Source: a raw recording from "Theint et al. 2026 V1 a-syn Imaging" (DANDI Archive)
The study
Lewy body dementias involve alpha-synuclein aggregates in cortical neurons and impaired visual perception. The authors injected primary visual cortex (V1) of Thy1-jRGECO1a mice with alpha-synuclein pre-formed fibrils, which seed aggregates, or a control solution, then imaged the awake mice through a cranial window over the following months.

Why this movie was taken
It is one of many recordings of spontaneous and visually evoked activity, not chosen for what it shows. Mouse 123, head-fixed, 7 months after injection (fibrils or control not stated), upper layers of V1, 200 µm deep. Two-photon imaging of the red calcium indicator jRGECO1a, which brightens when neurons and their processes fire; it does not report aggregates. Left: fluorescence, fixed contrast. Right: dF/F in the same field against each pixel's 30th percentile in this clip, 0% black to +60% white; faint flickering grain is photon noise. By protocol, gratings drifting in one of 8 directions were shown to the opposite eye for 1 s, with 3 s of gray between; onsets and directions are not in the file. The clip is an excerpt, 0 to 59.6 s, 150 frames 0.4 s apart, each averaging 4 raw frames (10 Hz), rigidly aligned and smoothed; motion in depth remains. Pixels 1.1 µm.

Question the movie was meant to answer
What activity, if any, appears in this V1 field while gratings are shown, and where and when?

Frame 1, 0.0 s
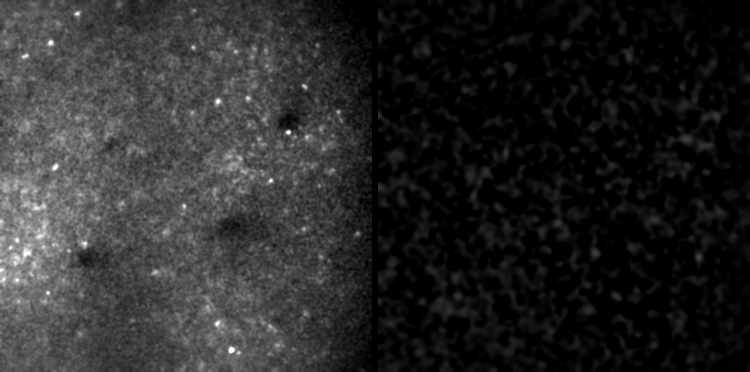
This patch of upper-layer V1 is quiet at the start: no cell body or process rises above the photon grain in dF/F, so neurons here are firing no more than at their own low level in this clip. The tissue at this depth is a felt of dendrites and axons (neuropil) around scattered excitatory cell bodies. In Thy1-jRGECO1a mice a subset of these, mainly pyramidal neurons, carries the indicator. Spikes open voltage-gated calcium channels, calcium binds the sensor, and it brightens within a fraction of a second, then fades more slowly.

In healthy mouse V1, thalamic and local recurrent input drives orientation-tuned cells, so each grating should recruit a different sparse subset, with running and arousal scaling the response. The study asks whether seeded alpha-synuclein alters this, but this mouse's treatment is not stated.

Resting fluorescence is mostly diffuse neuropil, with few cell bodies distinct. The dark gaps are probably blood vessels, which contain no indicator and absorb light. The small steady bright points, silent in dF/F, could be indicator trapped in lysosomes, as known for jRGECO1a, or autofluorescent lipofuscin; they cannot be read as aggregates. Whether a grating is on now is unknown.

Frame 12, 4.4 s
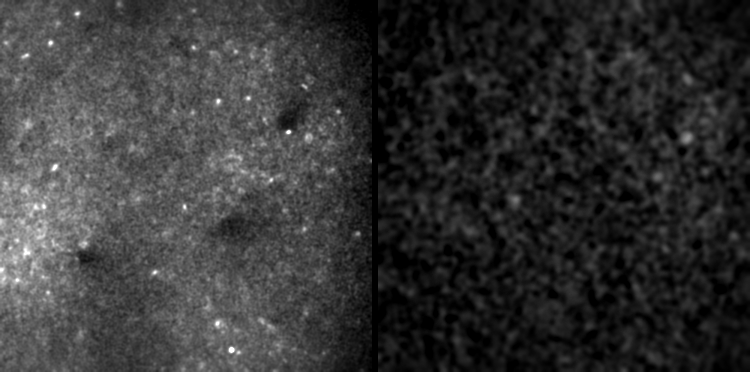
Upper-layer V1 shifts from near-silence to weak, widespread activity by 4.4 s. Neuropil fluorescence climbs step by step over about 1.2 s, by roughly 5%, and most around the upper vessel. A compact spot about the size of a cell body brightens by about 20% beside that vessel, in raw fluorescence as well as dF/F, so it is probably one neuron firing a short burst; two or three fainter spots may be others. A second site, at the edge of the brightest neuropil patch, lights at 2.0 s and again at 3.6 s, largely fading within one frame each time, as brief calcium transients recurring in one cell or process would.

A shared neuropil rise with few active cell bodies could reflect many axons and dendrites receiving common input, either from a grating or from a change in arousal; one rise without stimulus times cannot separate these. Tissue movement in depth is a rival, but the build-up is gradual and the fine tissue structure does not shift unusually with it, which favours calcium.

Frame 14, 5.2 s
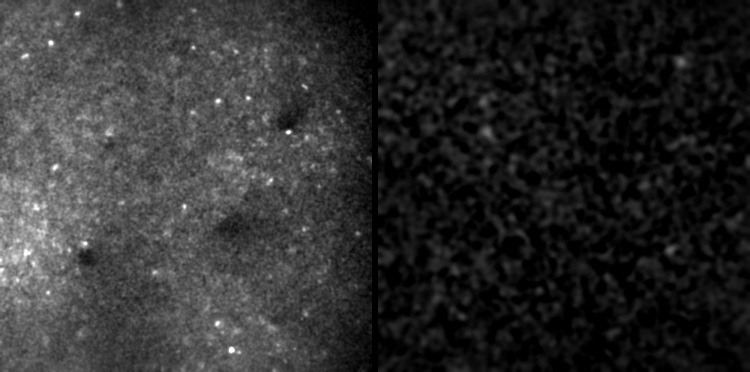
The brief neuropil activation does not last: by 5.2 s shared dF/F has fallen back toward its resting level, after a slight decline at 4.8 s. The putative neuron beside the upper vessel loses about half its signal by 4.8 s and is gone at 5.2 s, which fits a short burst followed by calcium clearance. Several other small spots light up as it fades. The site at the edge of the brightest neuropil patch flashes a third time at 4.8 s, so the same cell or process has probably fired again. Another, above the upper vessel, is strongest at 4.8 s, and one in the lower part of the field, lateral to the central vessel, is bright at 4.8 s and still present at 5.2 s, making it a good candidate for a real transient.

A bright dF/F spot beside the small upper-left gap has only one frame behind it. Activity that passes from site to site within a second suggests several sparsely firing cells rather than one common volley, and a grating response is not established.

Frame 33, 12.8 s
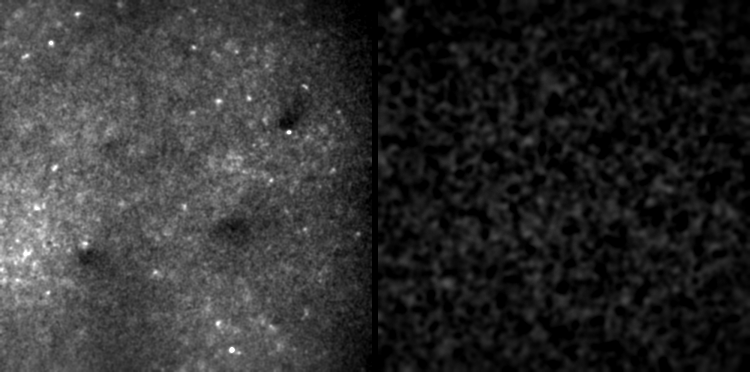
Several neurons fire close together between 6.4 and 7.6 s, the strongest recruitment so far, and a second group fires at 10.4 s. In the brighter neuropil between the upper and central vessels, one compact cell body brightens by about 40% at 6.4 s, stays up through 7.2 s and is nearly gone by 7.6 s. During its transient, the cell in the brightest neuropil patch peaks at 6.8 s, one lateral to the upper vessel at 7.2 s, and one low in the lateral field at 7.6 s; a cell in the upper field is weakly active throughout. Neuropil stays raised from 6.0 to 7.2 s, mostly in the upper field. A wave of staggered firing like this fits a shared drive reaching differently tuned cells.

At 10.4 s a neighbour about 13 µm from the first cell flares by about 43%, the upper-field cell fires again, and another above the upper vessel joins, with neuropil rising too. By 11.6 s the field is quiet; at 12.4 s there is only a weak, mainly lower-field rise and one single-frame spot.

The pair's two episodes start 4.0 s apart, the length of the stimulus cycle. Two episodes cannot show visual drive, but they are what it would look like.

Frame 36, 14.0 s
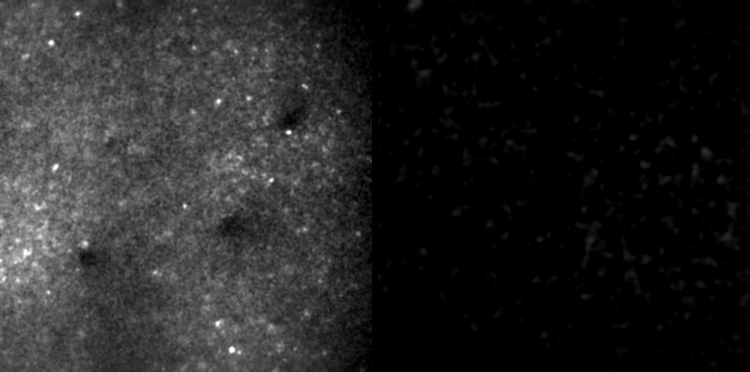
Upper-layer V1 stays without any clear cell-body firing, and its shared neuropil signal sinks further. Low dF/F across the field thins from 13.2 s and drops most abruptly between 13.6 and 14.0 s, when most of the field falls below its 30th-percentile baseline. Faint remnants persist mainly in the neuropil beside and below the upper and central vessels. No neuron from the earlier episodes reactivates convincingly.

If neural, the drop, about 6% in fluorescence since 13.2 s, would mean that many axons and dendrites lost some background calcium together, as when common input or arousal falls. The baseline is not zero firing, so there is room for such a dip. Tissue movement in depth could also lower fluorescence without any change in spiking, but the steady points and vessel gaps show no shift beyond their own noise at this step, so it is a possibility rather than something seen. No visual response is evident here, but without stimulus times that cannot be called a failure to respond.

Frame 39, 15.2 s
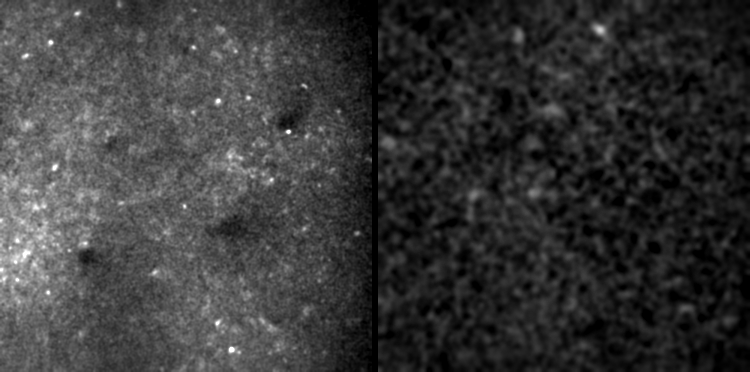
Upper-layer V1 swings from its trough into a shared, field-wide rise. The neuropil stays near silent at 14.4 s, recovers faintly at 14.8 s, then brightens over most of the field within one 0.4 s step. A sharp onset like this fits many axons and dendrites receiving input together, from a grating or a change in arousal.

Several compact spots about the size of cell bodies stand out at 15.2 s, the strongest two near the edge of the field beyond the upper vessel, with faint counterparts in raw fluorescence. They are probably neurons starting to fire, but one frame cannot show a rise and decay. One fainter spot has a short streak below it, possibly a dendrite. The pair active at 10.4 s does not clearly rejoin, so a different set seems involved.

The upper and central vessel gaps also change shape, so movement in depth may add to the diffuse rise. The field was still silent at 14.4 s, four seconds after the last episode, so a 4 s rhythm gains no clear support.

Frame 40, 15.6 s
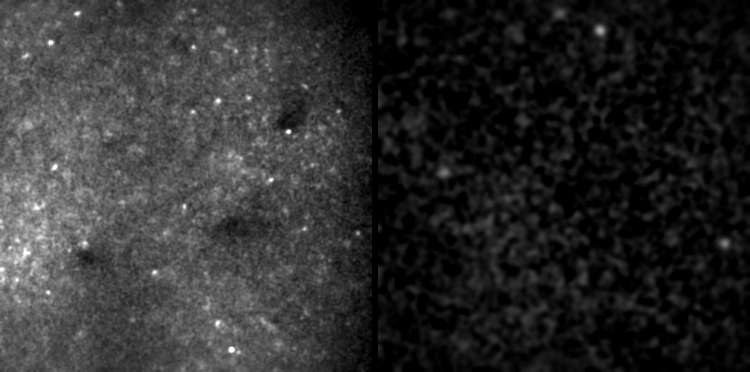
The shared rise in upper-layer V1 drops sharply within one 0.4 s step, back to about its average level for the clip so far, with neuropil signal left mainly in the lower half. In V1 of four Thy1-jRGECO1a lines the indicator lost half its signal in only about 110 to 180 ms after a response (PMC6181368), so a brief synchronous volley in many axons and dendrites could rise and fade this fast. Speed alone therefore does not separate shared input from tissue movement in depth. The fine tissue structure did shift somewhat around this rise and fall, so movement may contribute.

One of the two strongest spots near the edge beyond the upper vessel stays almost as bright in the same place while everything around it dims, so it is the best candidate for a neuron that really fired. Its partner has mostly faded, as have the weaker spots and the possible dendrite. New compact spots stand out elsewhere, one of them between the small upper-left gap and the brightest neuropil and another far lateral to the central vessel, but each needs a further frame. A visual response is still not established.

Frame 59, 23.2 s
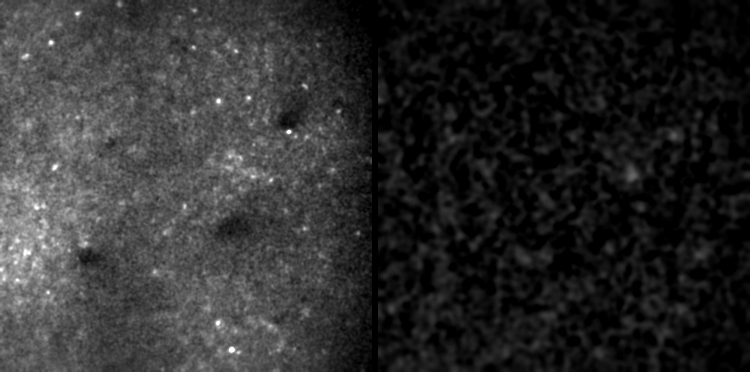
Two probable neurons keep firing while shared activity fluctuates, then upper-layer V1 is mostly quiet, with one weak field-wide rise and a few isolated spots. The best candidate from 15.6 s stays bright through 16.0 s, a transient of three frames, and is gone by 16.4 s, which needs continued spiking rather than one brief burst. The cell between the small upper-left gap and the brightest neuropil, faint at 15.6 s, peaks at 16.0 s and fades by 16.8 s. Neuropil rises again at 16.0 s, mainly in the lower field.

At 18.0 s one spot lights near the upper vessel, at 18.8 s one of the pair's sites between the vessels flickers faintly, and at 22.4 s a spot in the bright tissue beyond the lower-left gap lasts about three frames. At 20.8 s dF/F rises over most of the field and decays over the next two steps, with a compact spot near the small upper-left gap that outlasts one frame.

At 23.2 s a weak spot returns where the first cell of the pair fired at 6.4 s, with a raw counterpart. The pair's sites have now lit at 6.4, 10.4, 18.8 and 23.2 s, intervals near multiples of 4 s, which is compatible with the stimulus cycle though the last two signals are faint.

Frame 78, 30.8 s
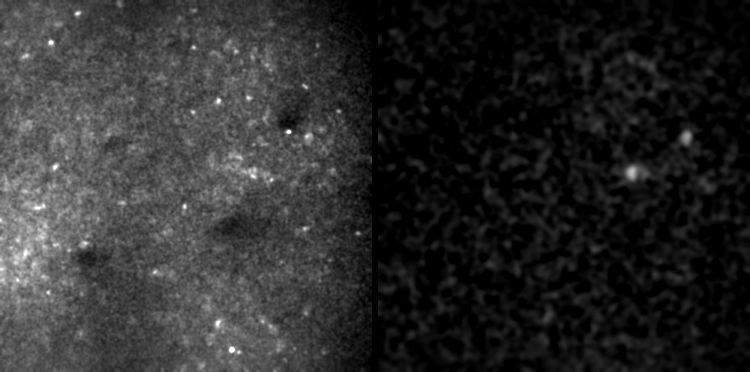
Neurons near the upper vessel fire in two separate episodes, at 26.8 s and at 30.4 to 30.8 s. At 26.8 s fluorescence jumps by about 8% over the whole field in one step and three compact cells stand out: one beside the upper vessel, brightening by about 30% at the site first seen at 4.4 s, one in the brightest neuropil near the field edge, and a weaker one in the upper field. Most of this is gone or fading by 27.2 s, leaving faint neuropil signal mostly around the upper vessel. So many processes and a few cell bodies are active together, as shared input would produce.

At 30.4 s the cell beside the upper vessel fires again, and the first cell of the pair between the vessels, active at 6.4 s, fires with it. Both brighten by about 30%, stay up at 30.8 s and stand out in raw fluorescence. A dim shoulder at 30.8 s lies where its neighbour fired at 10.4 s. Strong spots with little shared rise favour spiking in individual cells over tissue movement.

The pair's site lights 20.0 s after its 10.4 s episode and 24.0 s after its 6.4 s one, whole multiples of the stimulus cycle. That points toward grating drive, though three strong episodes without stimulus times cannot prove it.

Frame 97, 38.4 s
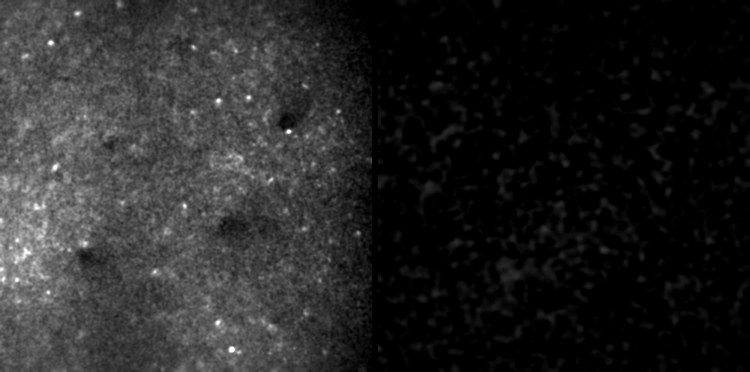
The two neurons near the upper vessel stop signalling quickly, and upper-layer V1 then shows almost no cell firing while its shared neuropil signal swings up and down. Both cells have lost nearly all their calcium signal by 31.2 s, as expected once spiking stops with an indicator that halves its signal within about 0.2 s in these mice (PMC6181368). Neither clearly fires again. A weak spot near the upper vessel at 34.4 s lasts a single frame.

Neuropil falls into a trough at 34.0 s, rises by 34.8 s, again at 35.6 s and at 38.0 s, and drops within one step to another trough at 38.4 s, when most of the field lies below baseline. At 38.0 s one compact spot lights in the upper field at the same place as at 26.8 s, again for one frame within a shared rise, so it may be one cell or process joining both. Common input coming and going could produce these swings; movement in depth may add to the last drop, when fine tissue structure also shifts somewhat.

If gratings continued on schedule, at least one began in this stretch without strong recruitment of cell bodies. Sparse labelling, unmatched direction or low arousal could explain that, so it does not show impaired vision.

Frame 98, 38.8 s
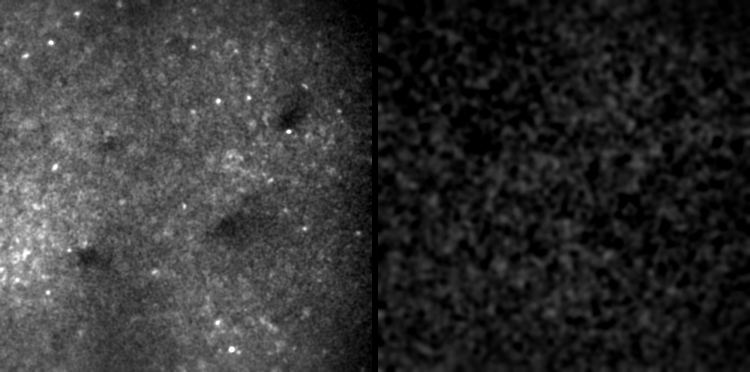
Upper-layer V1 comes out of its trough within one 0.4 s step, but no neuron clearly fires. dF/F returns faintly across most of the field, slightly more in the lower half and least toward the upper-left, and no compact soma-sized spot stands well above the grain.

A return of background input to axons and dendrites would do this: the gain is shared by neuropil throughout the field, and calcium in fine processes can rise within one frame. Tissue movement in depth may contribute, since fine structure shifted somewhat when the 38.4 s trough began, but the vessel gaps and steady points, probably trapped indicator or lipofuscin, change here no more than their own frame-to-frame noise, so they do not decide between the two.

A weak, broad rise without cell recruitment is not evidence of a grating response.

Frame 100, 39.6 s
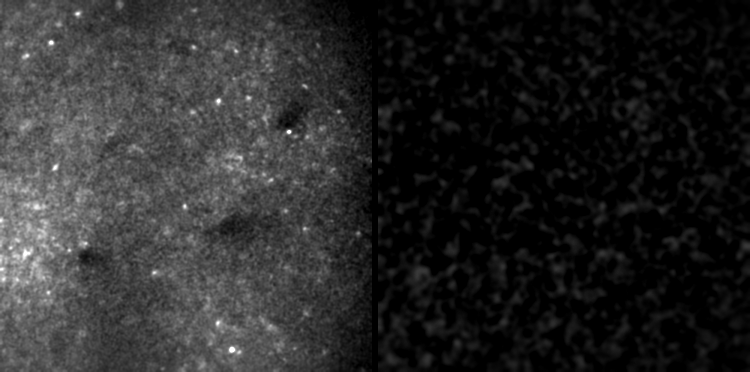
Upper-layer V1 sinks back toward its trough, with no sustained firing in any neuron. The shared signal that returned at 38.8 s is weaker at 39.2 s and mostly near baseline by 39.6 s, leaving faint remnants. A stepwise fall over two frames suits waning common input to axons and dendrites, with calcium cleared as spiking declines. Fine tissue structure stays essentially the same through this fall, so movement in depth is not needed to explain it, although it cannot be excluded.

At 39.2 s one compact, roughly soma-sized spot lights between the lower-left gap and the central vessel, faint at 38.8 s and again at 39.6 s. That rise and fall at one place is what a single brief burst looks like when the indicator fades within a few hundred milliseconds, so it is probably one neuron firing once. Nothing here links it to a grating.

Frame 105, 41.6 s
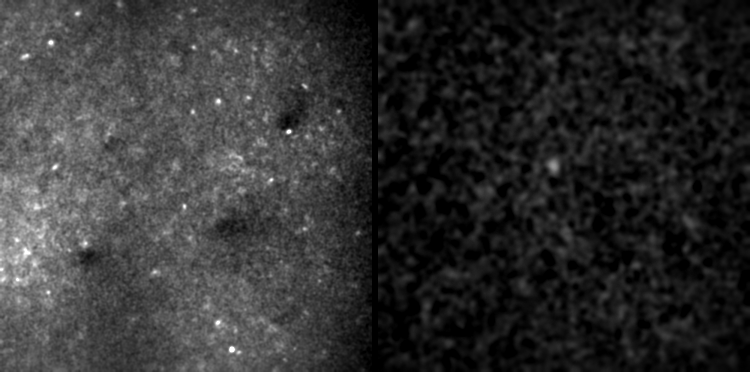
One neuron in upper-layer V1 may be starting to fire at 41.6 s, after two seconds in which no cell body was clearly active. A compact, roughly soma-sized spot brightens by about 24% between the small upper-left gap and the brighter neuropil patch. It was absent at 41.2 s and is weak in raw fluorescence. It lies some 60 µm from the clearest spot of 20.8 s, several cell widths away, so it is a different cell, and a single frame cannot show its decay.

Around it, the shared signal wavers: low at 40.0 s, up at 40.4 s, down again by 41.2 s, then up over most of the field with the spot. Reversals this quick are possible for calcium in neuropil, given how fast the indicator fades in these mice, and would then mean short volleys of common input. Movement in depth remains an alternative that nothing here specifically supports. A grating response is not established.

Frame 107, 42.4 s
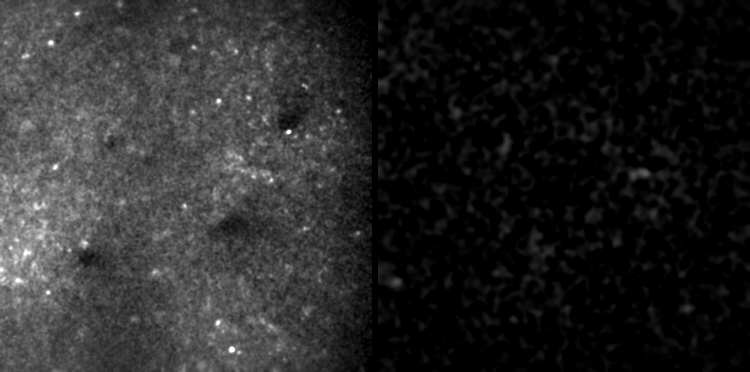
The possible neuron from 41.6 s did not keep firing: its spot is only a faint remnant at the same site at 42.0 s and is gone by 42.4 s. A fall over two frames at a fixed place fits a short burst followed by calcium clearance.

Shared neuropil signal drops in the same two steps, leaving much of upper-layer V1 at or below baseline. Two other compact spots light at 42.0 s. One, between the small upper-left and lower-left gaps, lasts a single frame but lies where weak spots also appeared at 6.8, 10.0 and 19.6 s, so it is probably a recurrently active cell or process. The other, well below and lateral to the central vessel, has a raw counterpart and is still faintly present at 42.4 s.

At 42.4 s a short streak appears between the upper and central vessels, just where the second cell of the pair fired at 10.4 s, after a faint signal at its neighbour at 42.0 s. This is probably weak firing in the pair or their dendrites. It comes 32 s after the 10.4 s episode, again a whole number of 4 s cycles, although no broad grating-like recruitment accompanies it.

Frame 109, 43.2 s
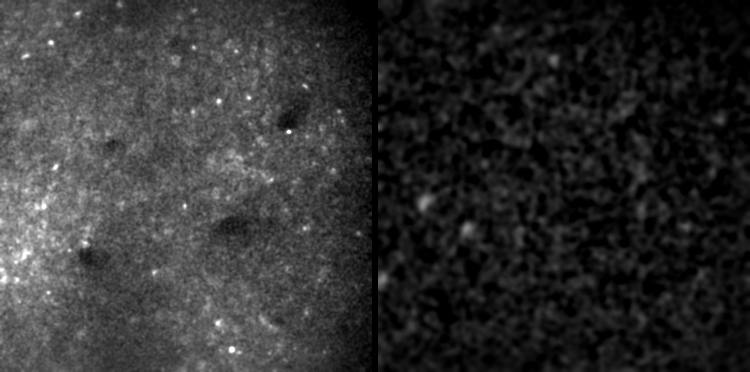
Two or three neurons in upper-layer V1 fire at 43.2 s, as the field comes out of a trough. At 42.8 s much of the field lies below baseline and the spot lateral to the central vessel has gone, while a faint trace remains where the streak was.

One 0.4 s step later, shared signal returns over most of the field and two compact, roughly soma-sized spots stand out by 20% or a little more: one just above the lower-left gap, the other in the bright tissue beyond it, toward the field edge. The second lies at the site that flashed at 2.0, 3.6, 4.8 and 6.8 s, so the same cell has probably fired again. A weaker spot in the upper field coincides with a faint round body in raw fluorescence, at the site of the cell active at 7.2 and 10.4 s.

Recurrence at fixed places favours spiking over something moving into focus, and three cells rising with the neuropil suggest shared input. Depth movement could still add to the diffuse part, and decay is needed to judge each burst.

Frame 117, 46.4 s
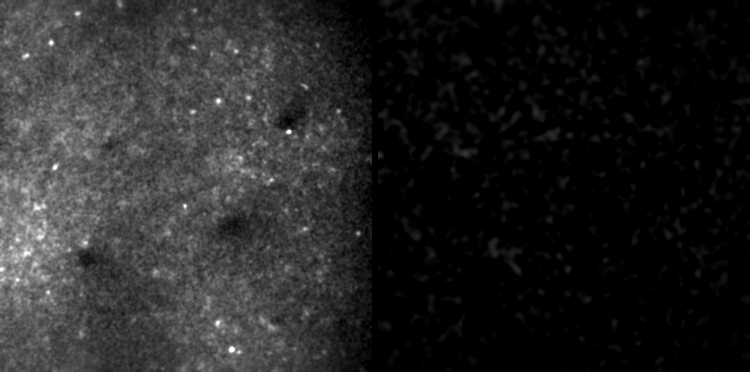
The neurons of 43.2 s stop firing, a new scattered set fires at 44.0 to 44.4 s, and upper-layer V1 then falls into a deep trough by 46.4 s. The spot toward the field edge is nearly gone by 43.6 s, while the one above the lower-left gap halves before vanishing, as a brief burst would.

At 44.0 s a spot cut by the field edge brightens by about 30% and stays up at 44.4 s, with shorter ones far lateral to the upper vessel and at the lower edge. At 44.4 s two more light, one just above the central vessel and one near the upper vessel. They lie roughly 40 and 60 µm from the cells that co-fired at 30.8 s, so they are different cells. Both last one frame, which is compatible with single brief bursts given the fast decay of jRGECO1a in these mice. At 45.6 s a spot beside the 43.2 s site above the lower-left gap rises and fades over three frames.

Shared neuropil signal fades by 45.2 s, first in the lower field, and nearly vanishes in one step at 46.4 s. Reduced common input would do this; depth movement is possible but not shown. Several cells firing within a second could be a grating response, but nothing times it to a stimulus.

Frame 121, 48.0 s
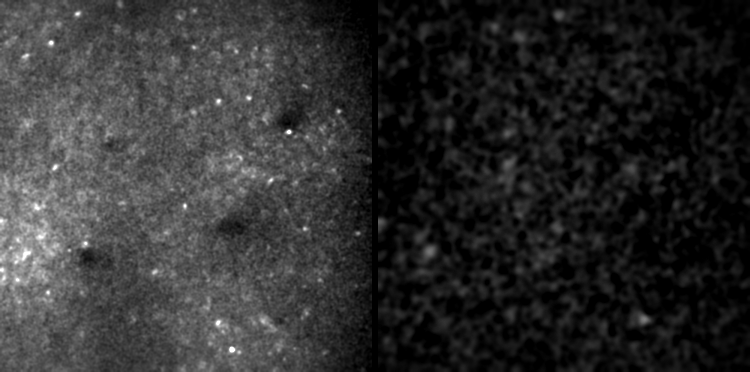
One neuron above the upper vessel probably fires a brief burst in this interval, while the rest of upper-layer V1 shows no lasting recruitment. A spot just above that vessel is present at 46.8 s, stronger at the same site at 47.2 s with a matching bright patch in raw fluorescence, and gone by 47.6 s. A two-frame build-up followed by loss within 0.4 s is what a short burst gives when the indicator halves in under 0.2 s, as in Thy1-jRGECO1a V1 (PMC6181368). At 46.8 s the first cell of the pair between the vessels also lights weakly, by about 15%.

Shared neuropil signal returns at 46.8 s, weakens by 47.6 s, and rises over most of the field at 48.0 s. Two compact spots then appear, one beyond the lower-left gap toward the edge and one below and lateral to the central vessel, where raw tissue is already bright. Either could be a neuron starting to fire, but each needs a decay.

Fine tissue structure shifts more than usual at 46.8 and 48.0 s, so movement in depth may add to these two shared rises. Visual drive remains unproven.

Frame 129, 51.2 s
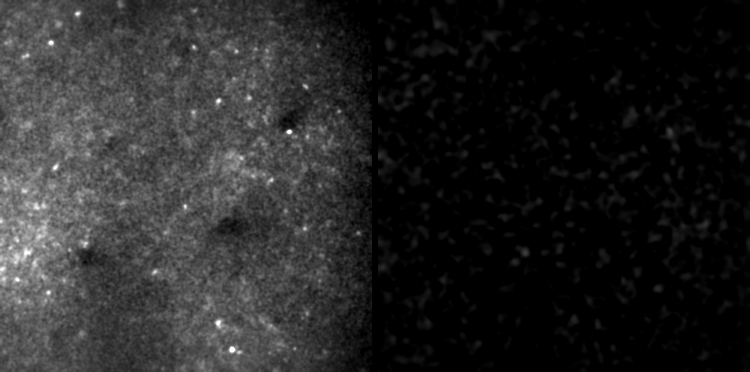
Several upper-layer neurons fire brief bursts one after another rather than together, before the field drops into a deep trough at 51.2 s. The candidate below and lateral to the central vessel holds its place at 48.4 s and fades by 48.8 to 49.2 s, which strengthens the reading of firing; the one beyond the lower-left gap had mostly faded by 48.4 s. A compact spot well above the small upper-left gap lights at 49.2 and 49.6 s. Another, between that gap and the field edge, brightens at 49.6 and 50.0 s, at a site also active at 6.0 s. Near the upper vessel a spot brightens by about 20% at 50.0 s and decays over the next two frames. Persistence and decay at fixed sites favour calcium transients.

At 50.8 s the first cell of the pair between the vessels lights again by about 17%, 4.0 s after its weak signal at 46.8 s, which fits the stimulus cycle.

Shared signal collapses between 50.8 and 51.2 s, and fine structure shifts with it, so depth movement may add to a fall in common input. The staggered bursts do not look like one common volley, but cells with different preferred directions would not answer the same grating.

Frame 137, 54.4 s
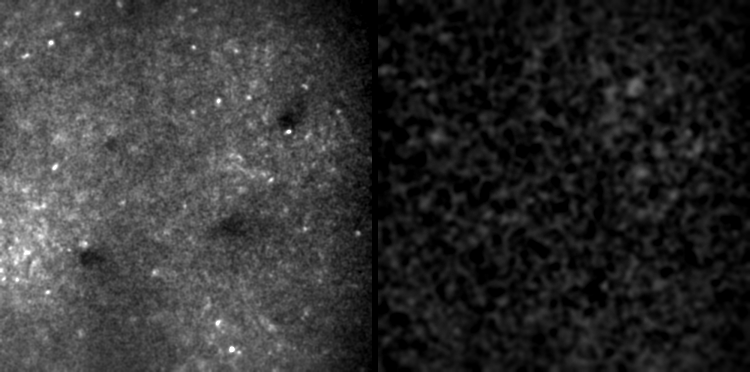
Upper-layer V1 comes out of its trough with isolated brief firing, stays nearly quiet, then shows a broader rise at 54.4 s. A compact soma-sized spot lateral to the central vessel lights at 51.6 s and is gone by 52.4 s; it lies at the site active at 4.8 to 5.2 s, so the same cell has probably fired again. Another, above the central vessel, stands out at 52.4 s, leaves a fainter remnant at 52.8 s and then disappears, as a short burst followed by calcium clearance would. It lies about 18 µm from the spot seen there at 44.4 s, so it is probably a neighbour. A spot cut by the lower field edge stays bright from 51.6 to 52.4 s and had also lit at 44.0 s.

Between 54.0 and 54.4 s neuropil brightens across the field, most around the upper vessel, with one compact spot above it and a weaker one between it and the central vessel, at the pair's second site. This resembles the 4.4 s episode, and the regional emphasis, with little change in fine tissue structure, favours shared input to local axons and dendrites over depth movement. Without stimulus times, visual drive remains unproven.

